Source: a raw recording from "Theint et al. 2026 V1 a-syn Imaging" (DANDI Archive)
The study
Lewy body dementias involve alpha-synuclein aggregates in cortical neurons and impaired visual perception. The authors inject primary visual cortex (V1) of Thy1-jRGECO1a mice with alpha-synuclein pre-formed fibrils, which seed aggregates, or a control solution, then image the awake mice through a cranial window over the following months.

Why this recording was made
It is one of many sampling spontaneous and visually evoked activity. This head-fixed mouse faced a black screen, with no gratings shown, 4 months after injection; the file does not say which injection it received. jRGECO1a, a red calcium indicator, brightens in neurons and their processes when they fire; this channel does not report aggregates. Left: fluorescence in upper-layer V1. Right: rise above baseline (dF/F, each pixel's 30th percentile in this clip; black 0%, white +60%) in the same field; faint flickering grain is photon noise. Pixels 1.1 µm; 150 frames, 0.4 s apart, 0 to 59.6 s, each averaging 4 raw frames (10 per second), so brief events are blurred. Excerpt of a 3000-frame recording, rigidly aligned, smoothed; motion in depth and bleaching uncorrected. Not chosen for its content; may be uneventful.

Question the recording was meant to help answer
How does cortical alpha-synuclein pathology affect spontaneous neuronal activity in V1?

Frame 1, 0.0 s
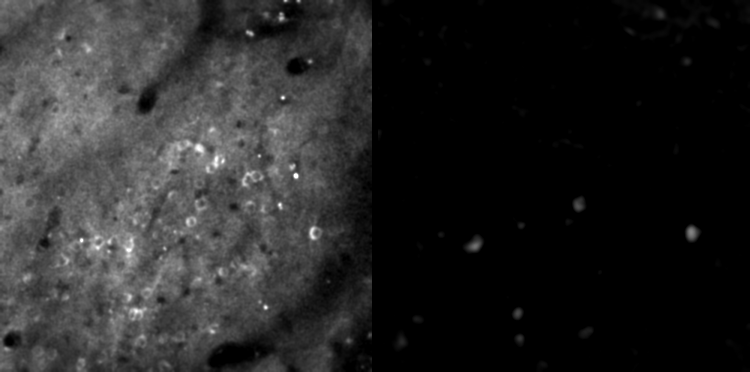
Upper-layer V1 of an awake mouse is being filmed, where pyramidal neurons process input from the eyes and are embedded in a dense felt of dendrites and axons (neuropil). When a neuron spikes, calcium enters through voltage-gated channels, binds jRGECO1a and brightens the cell; the signal then outlasts the spikes as calcium is pumped out and the indicator releases it. The indicator carries a nuclear export signal, so many somata appear as rings, while blood vessels lack it and appear as dark tracks and holes. The small, solid bright spots are probably indicator held in lysosomes, which is known in Thy1-jRGECO1a mice, whereas nucleus-filled, unhealthy cells were not seen in them (PMC6181368); autofluorescent deposits remain possible, and this channel cannot tell.

With only a black screen, activity should come mainly from recurrent cortical circuits, thalamic input and arousal. The study asks whether alpha-synuclein seeding alters this ongoing firing, but this animal's injection is unknown.

The network is now in a sparse state. Roughly ten somata are above baseline, most strongly an isolated ring-shaped neuron and one in a cluster on the other side of the field, while most visible neurons and the neuropil are near or below baseline. These cells probably fired during or shortly before this frame. The faint streaks beside the large vessel are more likely tissue motion than firing.

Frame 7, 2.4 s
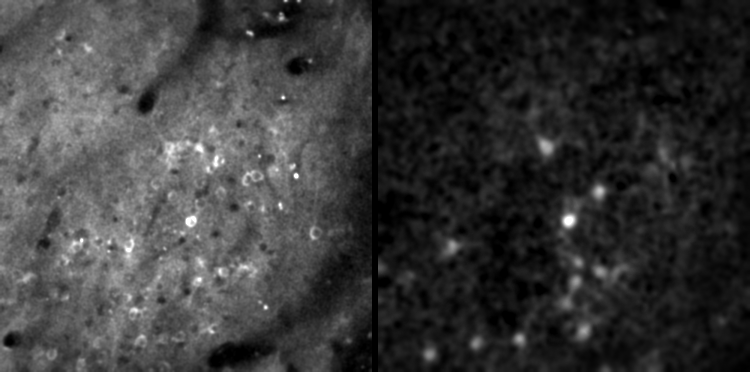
V1 has moved from sparse firing to broader participation, though different neurons follow different time courses. The isolated ring-shaped neuron returned to near baseline within about 0.8 s, as expected once spiking stops and calcium is cleared. One central neuron instead climbed from 0.4 s, was brightest at 1.6 to 2.0 s and is only now easing. A rise that long probably reflects a sustained burst, with calcium entering faster than it is removed.

At about 1.2 s, several somata and the neuropil rose together. One neuron lit up along with a curved process, probably a dendrite, which suggests calcium entered both compartments, perhaps through back-propagating spikes. That event faded by 2.0 s. Now the neuropil is up again and additional somata are active, mostly in the lower half of the field. Shared synaptic input or arousal could drive these two rises, but depth motion could add to the diffuse part. Cells below the central neuron lit successively, but that does not establish propagation between them.

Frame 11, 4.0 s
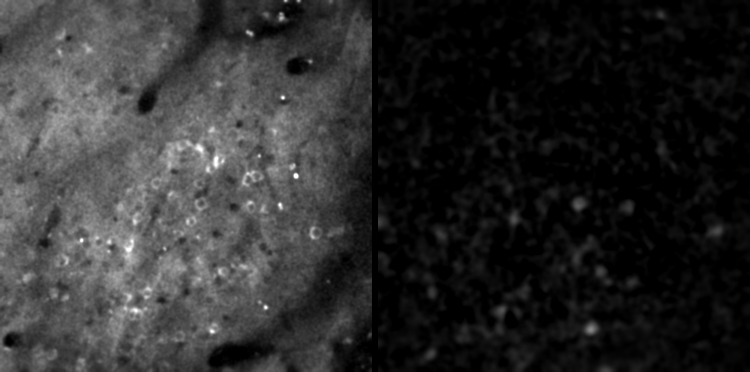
V1 hands its activity from one small set of neurons to another, then falls quiet. The central neuron that had been bursting loses about half its signal by 2.8 s, is weak by 3.2 s and near baseline by 3.6 s, so its spiking had probably stopped or slowed and calcium was being cleared. Two neighbouring neurons below it climb together and peak at 3.2 s; at 3.6 s both are dimmer but still raised. A thin process lights up with one of them, probably a dendrite, consistent with calcium entering both compartments. Their matched timing suggests shared input or coupling, though two cells in one event cannot tell these from coincidence. By 3.6 s other somata are at least as bright, including a central one and two lower in the field.

By 4.0 s these cells have largely faded and the neuropil signal has dropped across almost the whole field. A withdrawal of shared synaptic drive would silence somata and neuropil together, although a small shift in depth could add to so abrupt and uniform a drop.

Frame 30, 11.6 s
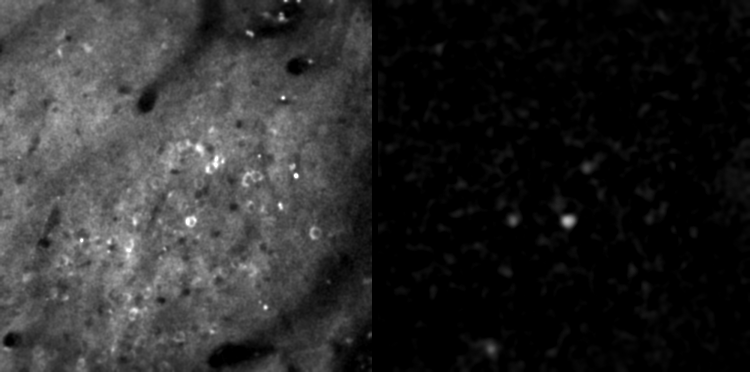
V1 falls into a deeper lull, rises broadly, then returns to sparse firing. At 6.4 s almost every soma and the neuropil are near or below baseline, quieter than at 4.0 s. By 8.0 s, and still at 9.2 s, the neuropil is raised across most of the field, then drops again by 10.0 s. This slow waxing and waning probably reflects shared synaptic drive or arousal, although depth motion could contribute.

Individual neurons do not simply follow that tide. During the rise, one neuron near the large lower vessel brightens strongly, its elongated signal perhaps including a proximal dendrite, and is fading by 9.2 s. After the neuropil falls, the central ring-shaped neuron, the same cell that burst from 1.2 to 2.4 s, brightens weakly at 10.0 s, drops back, and is the brightest cell now, so it has probably just fired again. A neighbour to its left bursts to saturation at 4.4 s, stays weakly active to 6.0 s, falls silent at 6.4 s, and is active again from 10.4 s, peaking at 11.2 s and fading now. Both cells therefore fire in repeated bouts, at different times.

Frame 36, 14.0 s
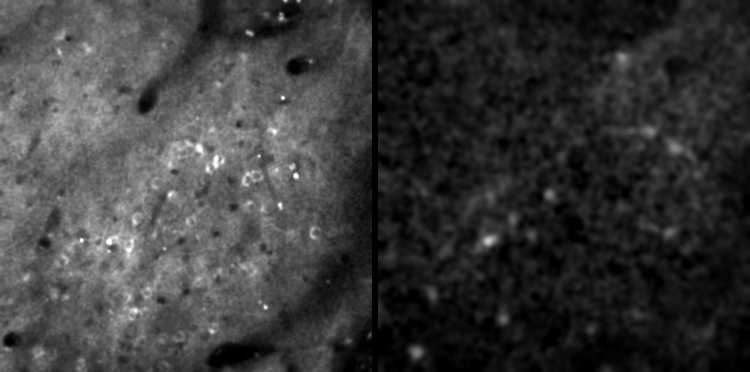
V1 goes from near silence to another broad activation, recruiting mostly different neurons from those active before. The central ring-shaped neuron falls sharply by 12.0 s, and by 12.4 s almost every soma and the neuropil are near or below baseline. Between 12.8 and 13.2 s the neuropil rises across most of the field and stays up. So fast and widespread a rise suggests shared synaptic drive or arousal, though depth motion could add to it.

Individual somata peak slightly later. At 13.6 s one neuron in the lower-left cluster and another toward the upper right flare. The upper-right cell has faded considerably by 14.0 s, while a thin process beside it, probably its dendrite, stands out and a neighbour brightens. The lower-left cell is dimming more slowly.

The central neuron, apart from a weak return at 12.8 s, does not join in, but its left neighbour is active again at 13.2 and 13.6 s, supporting repeated bouts. Shared drive therefore probably recruits selected cells rather than exciting all equally.

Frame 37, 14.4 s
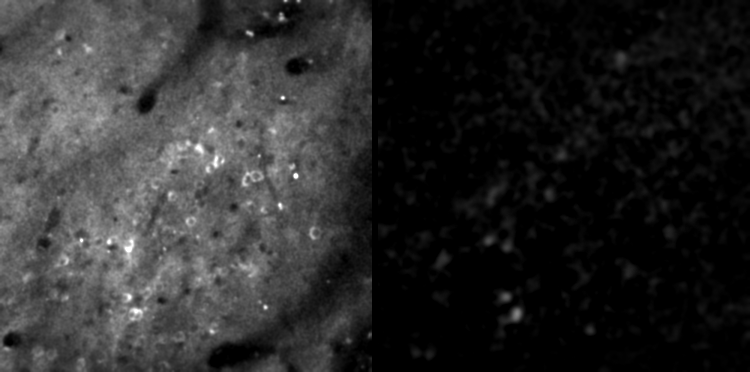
V1 ends the broad activation abruptly and returns to sparse firing. Within 0.4 s the neuropil falls to near or below baseline across almost the whole field. The two upper-right neurons and their thin processes fade with it, while the lower-left neuron that flared at 13.6 s keeps only a faint signal. Loss of the shared drive would let calcium be cleared from somata and dendrites together. In V1 of other Thy1-jRGECO1a mice the somatic signal halves in about 0.11 to 0.18 s after a visual response (PMC6181368), so a drop within one 0.4 s step needs no depth motion. The fixed bright spots also keep their brightness across it, which weakens the case for a shift.

Not every neuron follows the fall. Two neighbouring ring-shaped somata in the lower cluster are now the strongest in the field, having been inconspicuous at 14.0 s, so they probably fired as the others went quiet. The repeatedly active neuron left of centre has returned to near baseline.

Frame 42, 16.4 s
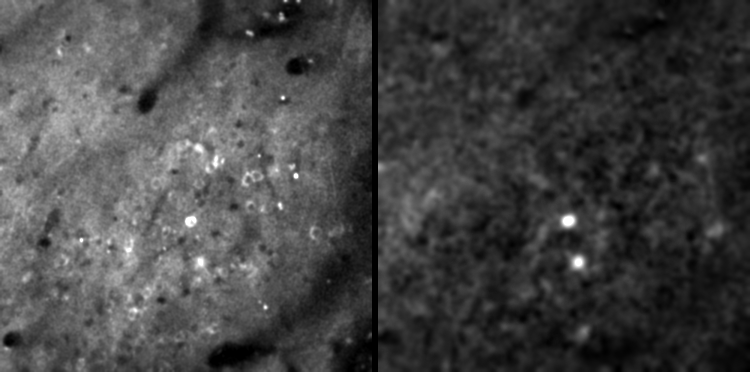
V1 passes through near silence, then two neurons fire strongly as the wider network signal begins to climb. By 14.8 s the two lower-cluster somata have faded and the neuropil is below baseline, while the central ring-shaped neuron, the one that burst at 11.6 s, is active again. It holds a moderate signal to 15.6 s, then jumps by 16.0 s as a neuron just below it flares from almost nothing. Both reach the top of the dF/F scale and stay there, probably reflecting bursts. Fine processes around the lower cell light up briefly at 16.0 s, one running obliquely from its soma, probably its dendrites taking up calcium with it.

The neuropil edges up from 15.6 s and surges only now, to about 11% above baseline, the highest level so far. The ring-shaped neuron was therefore active in a deep lull, while the lower cell fired at the start of the climb; neither lead shows that they triggered it. So broad a surge probably reflects shared drive or arousal, and a thin process beside the far-right cell lights up with it.

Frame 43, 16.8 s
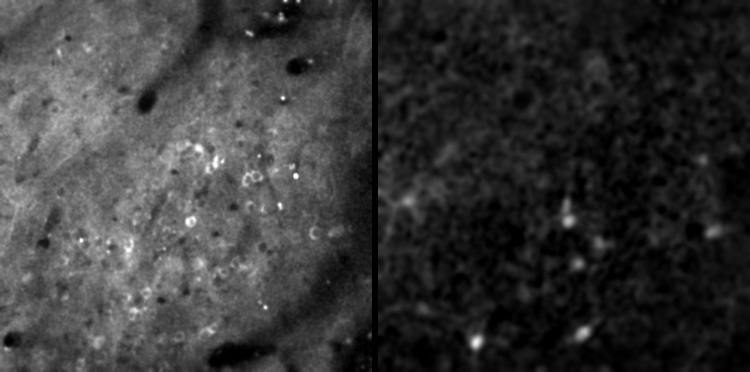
V1's broad surge halves within one frame, and activity passes from the two central neurons to others nearer the lower edge. Both bursting somata dim sharply, the lower one more, so their firing has probably stopped or slowed while calcium is cleared. The ring-shaped neuron still glows, and a faint oval has appeared just above it, probably a second, slightly out-of-focus soma rather than a process.

Two neurons near the bottom are now the brightest: one was weakly active at 16.4 s and the other was near baseline, so both probably fired as the central pair declined. At the left edge, a soma-like spot already raised at 16.4 s now shows branching processes, consistent with calcium in a cell and its dendrites.

These processes also stand out in raw fluorescence, as active dendrites should, because the indicator itself brightens. The dark holes and fixed bright spots around them look unchanged, so the movie gives no sign of refocusing. The neuropil has been climbing since 15.6 s and peaked for a single frame, so this rise is brief but probably a real shared event.

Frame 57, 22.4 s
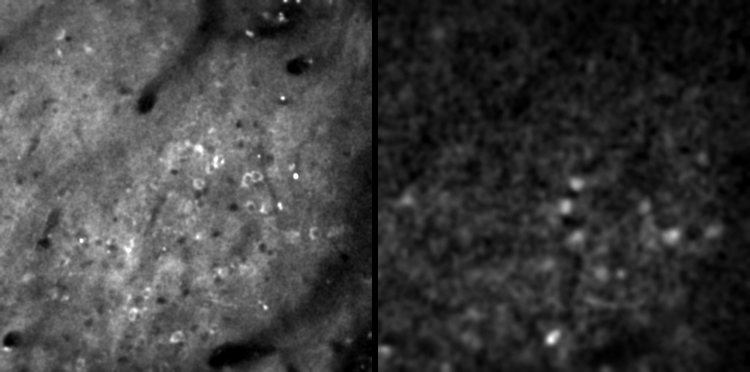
V1 falls almost silent, then recruits successive small groups of neurons as the neuropil rises and falls. At 17.6 s the neuropil is below baseline, yet one neuron near the lower edge is still bright. It stays level from 16.8 to 17.6 s, then loses more than half its signal by 18.0 s, so it was probably firing throughout rather than clearing calcium slowly; by 18.8 s it is nearly quiet.

By 19.6 s the neuropil is up in the lower and right part of the field with two adjacent somata just above the central ring-shaped neuron, the right one much brighter, and several lower cells, probably sharing synaptic drive. The ring-shaped neuron itself stays at baseline, so close neighbours are recruited separately. Most have dimmed by 20.4 s. At 21.6 s a neuron lower in the centre peaks with processes on both sides, consistent with calcium in soma and dendrites, as it also did more weakly at 18.0 s; it is dimmer now but not gone.

The neuropil is clearly raised again and a different combination of cells is active. A lower neuron and one at the right repeat from 19.6 s, so some cells are re-recruited.

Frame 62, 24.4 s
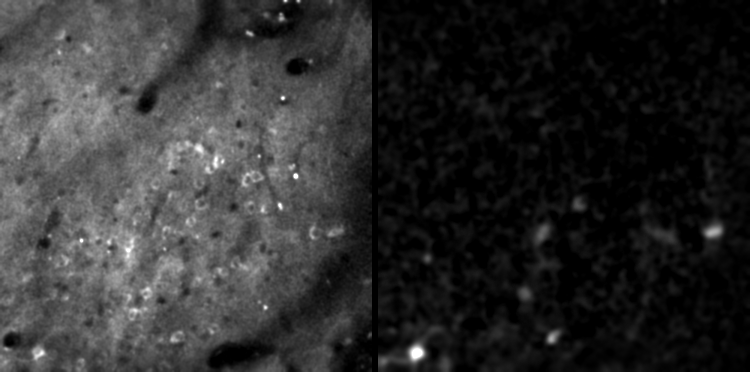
V1 keeps its broad background raised for about 1.5 s while active neurons turn over, then drops it, leaving a few cells bright. At 22.8 s a left-edge neuron and two at the right peak as the central cells lit at 22.4 s mostly fade; by 23.2 s other neurons lower in the centre take over. A long, curved process in the lower right is visible from 22.4 to 23.2 s with no obvious parent soma, so it may be a dendrite of a cell outside this plane, or an axon.

Two neurons outlast these handovers. The far-right cell stays active, dipping at 23.6 s and recovering, which suggests repeated bursts; the one near the bottom dims gradually, as its firing slows and calcium clears.

Between 24.0 and 24.4 s the neuropil falls almost everywhere, while a lower-left corner neuron flares from a faint signal. Shared drive may have waned as this cell burst, though depth motion could sharpen the drop and the flare.

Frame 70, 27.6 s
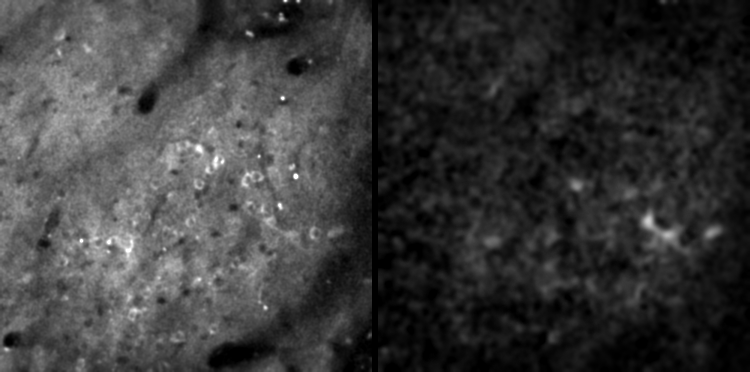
V1 keeps passing activity between small groups of neurons, through a brief lull, and ends in a broad rise with one strikingly bright process. The lower-left corner neuron stays bright through 24.8 s, dims sharply by 25.2 s and is near baseline by 25.6 s, as expected once its burst ends and calcium is cleared. Meanwhile the neuropil recovers modestly, two neighbouring neurons right of centre light up together at 24.8 s, and a neuron below them peaks at 25.2 s as they fade. At 25.6 s a left-edge soma-like spot glows with branching processes, probably the cell seen at 16.8 s.

The neuropil falls at 26.0 s, yet a soma right of centre still brightens at 26.4 s, so individual firing again does not require a raised background. As the neuropil climbs from 27.2 to 27.6 s, a bent, branching process flares at the right, probably a dendrite filling with calcium, while the far-right neuron is active again. The same site was bright at 19.6 to 20.4 s and 22.4 to 23.2 s, which points to repeated activation. The ring-shaped neuron and the fixed bright spot beside it do not change as the process flares, so a depth shift is an unlikely cause.

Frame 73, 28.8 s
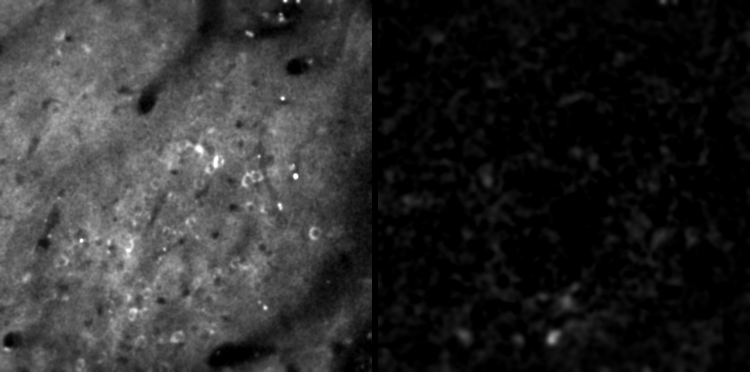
V1 briefly recruits a new pair of neurons during the broad rise, then falls almost silent. At 28.0 s, with the neuropil still raised, two neighbouring somata above the centre flare together. One lights a thin process rising from it, probably a dendrite taking up calcium with the soma, perhaps through back-propagating spikes. Both dim sharply by 28.4 s. Their joint timing fits shared input.

The neuropil falls in two steps, at 28.4 and 28.8 s, as if shared drive were waning. A neuron near the lower edge instead strengthens from 28.0 s and outlasts the fall, again showing firing that does not follow the background.

The branching process and the far-right cell decline over the same two frames, as calcium is cleared from both. The ring-shaped neuron between them brightens briefly at 28.4 s and is back near baseline now. The fixed bright spot and dark holes around these cells look the same throughout, so these changes more likely reflect firing and clearance than movement through the focal plane.

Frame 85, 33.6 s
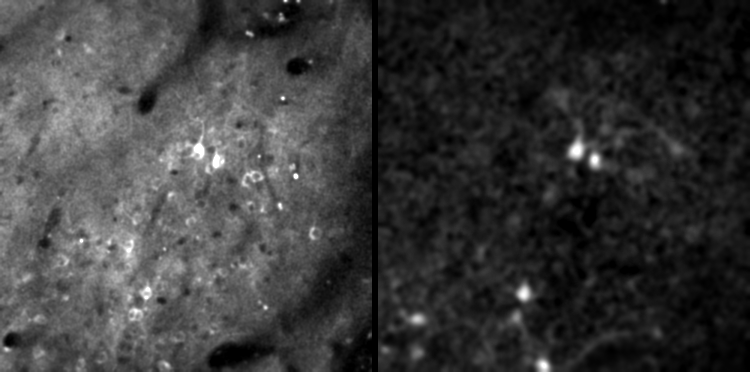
V1 stays mostly quiet for about four seconds, then enters a strong broad activation. From 28.8 to 31.2 s only weak, shifting groups of neurons respond, including a faint joint return of the pair above the centre at 30.8 s, and the slight rise toward the lower right at 30.4 s fades. At 32.0 s, with the neuropil near its lowest, the central ring-shaped neuron is active almost alone. By 32.8 s it is dark and its left neighbour is active, so these cells again fire without a raised background.

Between 32.8 and 33.6 s the neuropil rises across nearly the whole field. The pair above the centre now saturates together, again with a rising process, probably a dendrite. A third joint event makes coincidence less likely and favours shared input or coupling. Several lower neurons also flare. One at the bottom edge saturates with a long, curved process running from it toward the lower right, probably its dendrite, and distinct from the parentless process seen at 22.4 s. Such large, selective rises most likely reflect bursts under shared drive, though a small shift in depth cannot be excluded.

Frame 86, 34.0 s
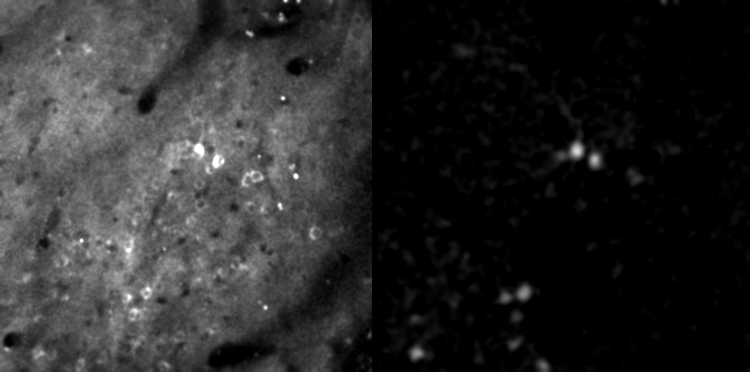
V1's broad activation collapses within 0.4 s, while the neurons that fired hardest still hold calcium. The neuropil drops to near or below baseline almost everywhere and the curved process at the lower edge vanishes, yet the pair above the centre remains clearly bright, only moderately dimmer. Loss of shared drive fits this pattern, because thin processes generally clear calcium faster than somata, whose volume is large relative to their membrane.

Rapid clearance can account for the speed, since jRGECO1a signals in Thy1 mice halve within about 0.2 s (PMC6181368). The left cell of the pair changes from a teardrop with a rising process to a rounder soma with only a faint trace of it, and its partner looks more ring-like in raw fluorescence. Both are returning to their quiet appearance, as expected when calcium falls, although a small depth shift may add to it.

Lower down, the flaring neurons dim, but a soma just left of the brightest one appears and another in the lower-left cluster strengthens from a weak signal. Both may have fired as the background fell.

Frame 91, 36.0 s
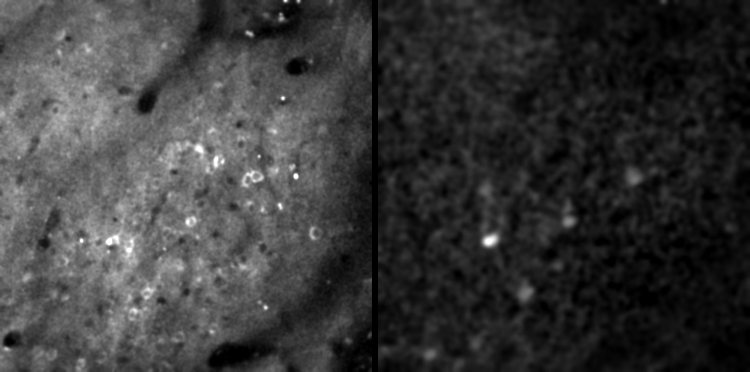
V1 finishes clearing the calcium left by the broad activation, returns to sparse firing, then enters another broad rise. The pair above the centre falls sharply by 34.4 s and is faint at 34.8 s. This fits their firing having stopped or slowed while calcium was pumped out. They return together, weakly, at 35.2 s and fade again by 35.6 s.

The neuropil recovers unevenly, slightly toward the right at 34.8 s, then in the upper half at 35.2 s, when two upper somata and several thin processes below and left of the pair briefly light up. These processes may be active dendrites, but a tilt or depth shift could produce the same patchiness, so this is not evidence of a travelling wave.

At 35.6 s the central ring-shaped neuron is the clearest active cell and it holds about the same signal to 36.0 s, while a neuron left of centre jumps from near baseline to saturation, probably a burst. The neuropil is by now about 6% above baseline, as high as at 33.6 s, yet few somata are bright. A broad neuropil rise therefore need not bring many of these cells to fire, perhaps because it partly reports incoming axons.

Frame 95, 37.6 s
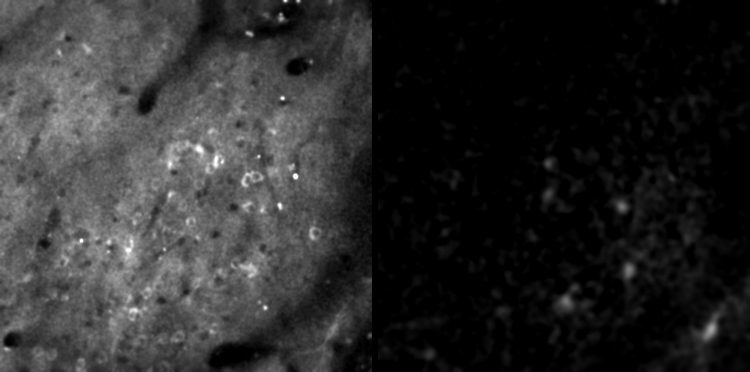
V1 keeps relaying activity through small groups of neurons, recruits an unusually wide set at 36.8 to 37.2 s, then its neuropil signal collapses. The neuron left of centre dims through 36.8 s, as expected after a short burst, while a cell further left climbs to saturation and fades in turn. Their staggered timing does not show that one excited the other. By 36.8 s a neuron right of centre flares together with another above and left of the central ring-shaped neuron. Both stay bright through 37.2 s, when a faint process rises above the right one, perhaps its dendrite, and both are falling by 37.6 s. Close to the corner neuron of 24.4 s, a separate cell peaks at 36.4 and 37.2 s with a dip between, suggesting two bouts.

By 37.6 s most somata and the neuropil have dropped, especially in the upper left, yet a branching process by the large vessel at the lower right, growing since 36.8 s, stays bright. It lies apart from the curved processes seen earlier and is probably a dendrite of another cell. The tissue around it looks unchanged, so it probably holds calcium from its own activity. Unlike at 34.0 s, this process outlasts many somata.

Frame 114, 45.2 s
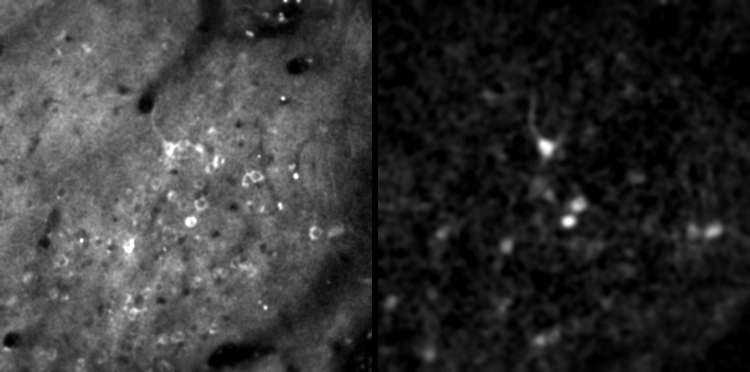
V1 alternates between modest neuropil rises and sparse firing before several central neurons become strongly active. At 38.8 s an upper-right and a lower-left neuron stand out against a slightly raised neuropil. By 40.0 s the neuropil is low, yet a neuron near the lower-left corner saturates, so strong single-cell firing again occurs without a raised background. Two neurons right of centre brighten together at 42.8 s and have faded by 44.0 s.

The central ring-shaped neuron is bright from 44.0 s and still is now, suggesting sustained or repeated spiking, and its upper neighbour has joined it. At 43.6 to 44.0 s an isolated upper-left neuron also lights up.

A soma above the centre strengthens from 44.0 s and now lights a long, curved process, probably a dendrite sharing its calcium rise. This is the same soma and process that lit at 1.2 s, again with the ring-shaped neuron, its upper neighbour and the upper-left cell, so part of a group has been re-recruited, probably by shared input. The pair that flared at 28.0 and 33.6 s lies beside it and stays silent. The far-right cell is also active.

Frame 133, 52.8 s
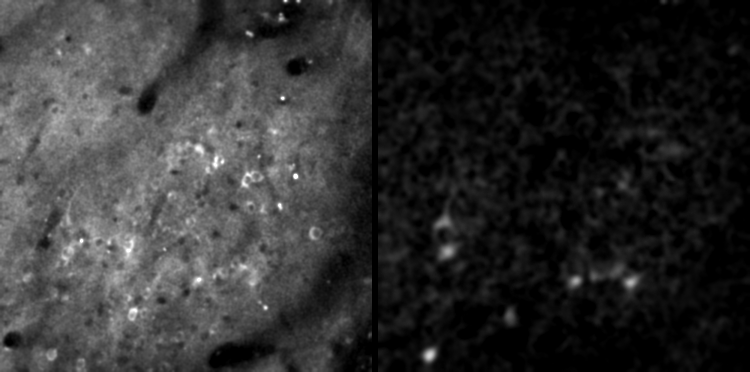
V1 goes from strong central firing through a broad rise to a deep lull, then re-recruits scattered cells. By 46.0 s the neuropil has climbed about 8% above baseline, most in the lower right, and a neuron at the bottom edge saturates with its long process; by 46.4 s it is still saturated while the ring-shaped neuron, its neighbour and the soma above are near baseline. At 47.6 s almost every soma and the neuropil have fallen, leaving one clear soma near the left edge. This gap is several times the indicator's decay, long enough for the calcium to be cleared.

At 48.0 s the central ring-shaped neuron returns with the soma above the centre, and by 48.8 s it is bright with two cells below it instead, so its partners vary even within a bout. It returns moderately at 51.2 s and is weaker at 51.6 s, when the ring-shaped neuron at the right peaks.

Now it is dark, and two lower-central neurons, a lower-left one and a left-side pair are active over a low neuropil. One of that pair shows a rising process, probably a dendrite. It was not visible one frame earlier, while the vessel and fixed spots beside it look the same, which favours calcium entry over refocusing.

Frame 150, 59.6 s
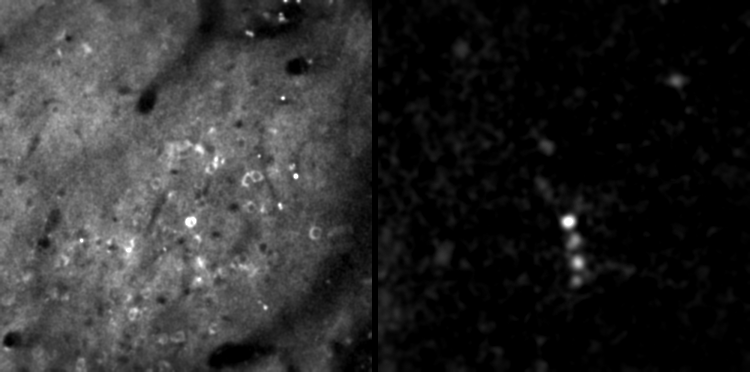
V1 ends the clip with the central ring-shaped neuron firing in two bouts with neurons just below it, the first over a low neuropil and the second as a wider group fires. By 54.0 s this cell and a lower neighbour saturate together, dip by 54.8 s and are bright again at 55.2 s, so they probably burst twice. Both have faded to about half by 56.0 s, when cells to their right, including the ring-shaped neuron at the right, are active too. The central soma stays visible in raw fluorescence as it dims, favouring real calcium clearance over lost focus.

The neuropil rises modestly at 57.2 s with only weak, scattered somata, apart from a bright cell at the lower-left edge, then more strongly at 58.8 s, to about 7% above baseline. At that moment the soma above the centre, the two cells above and below the ring-shaped neuron and an isolated upper-left neuron flare together, as at 1.2 s. The ring-shaped neuron and its lower partner saturate one frame later and are still bright now, after the neuropil has dropped. This repeat of a group, and the repeated pairing within it, favours shared input or coupling, without establishing synaptic connections. Without the injection identity or a comparison recording, the pattern cannot be attributed to alpha-synuclein.

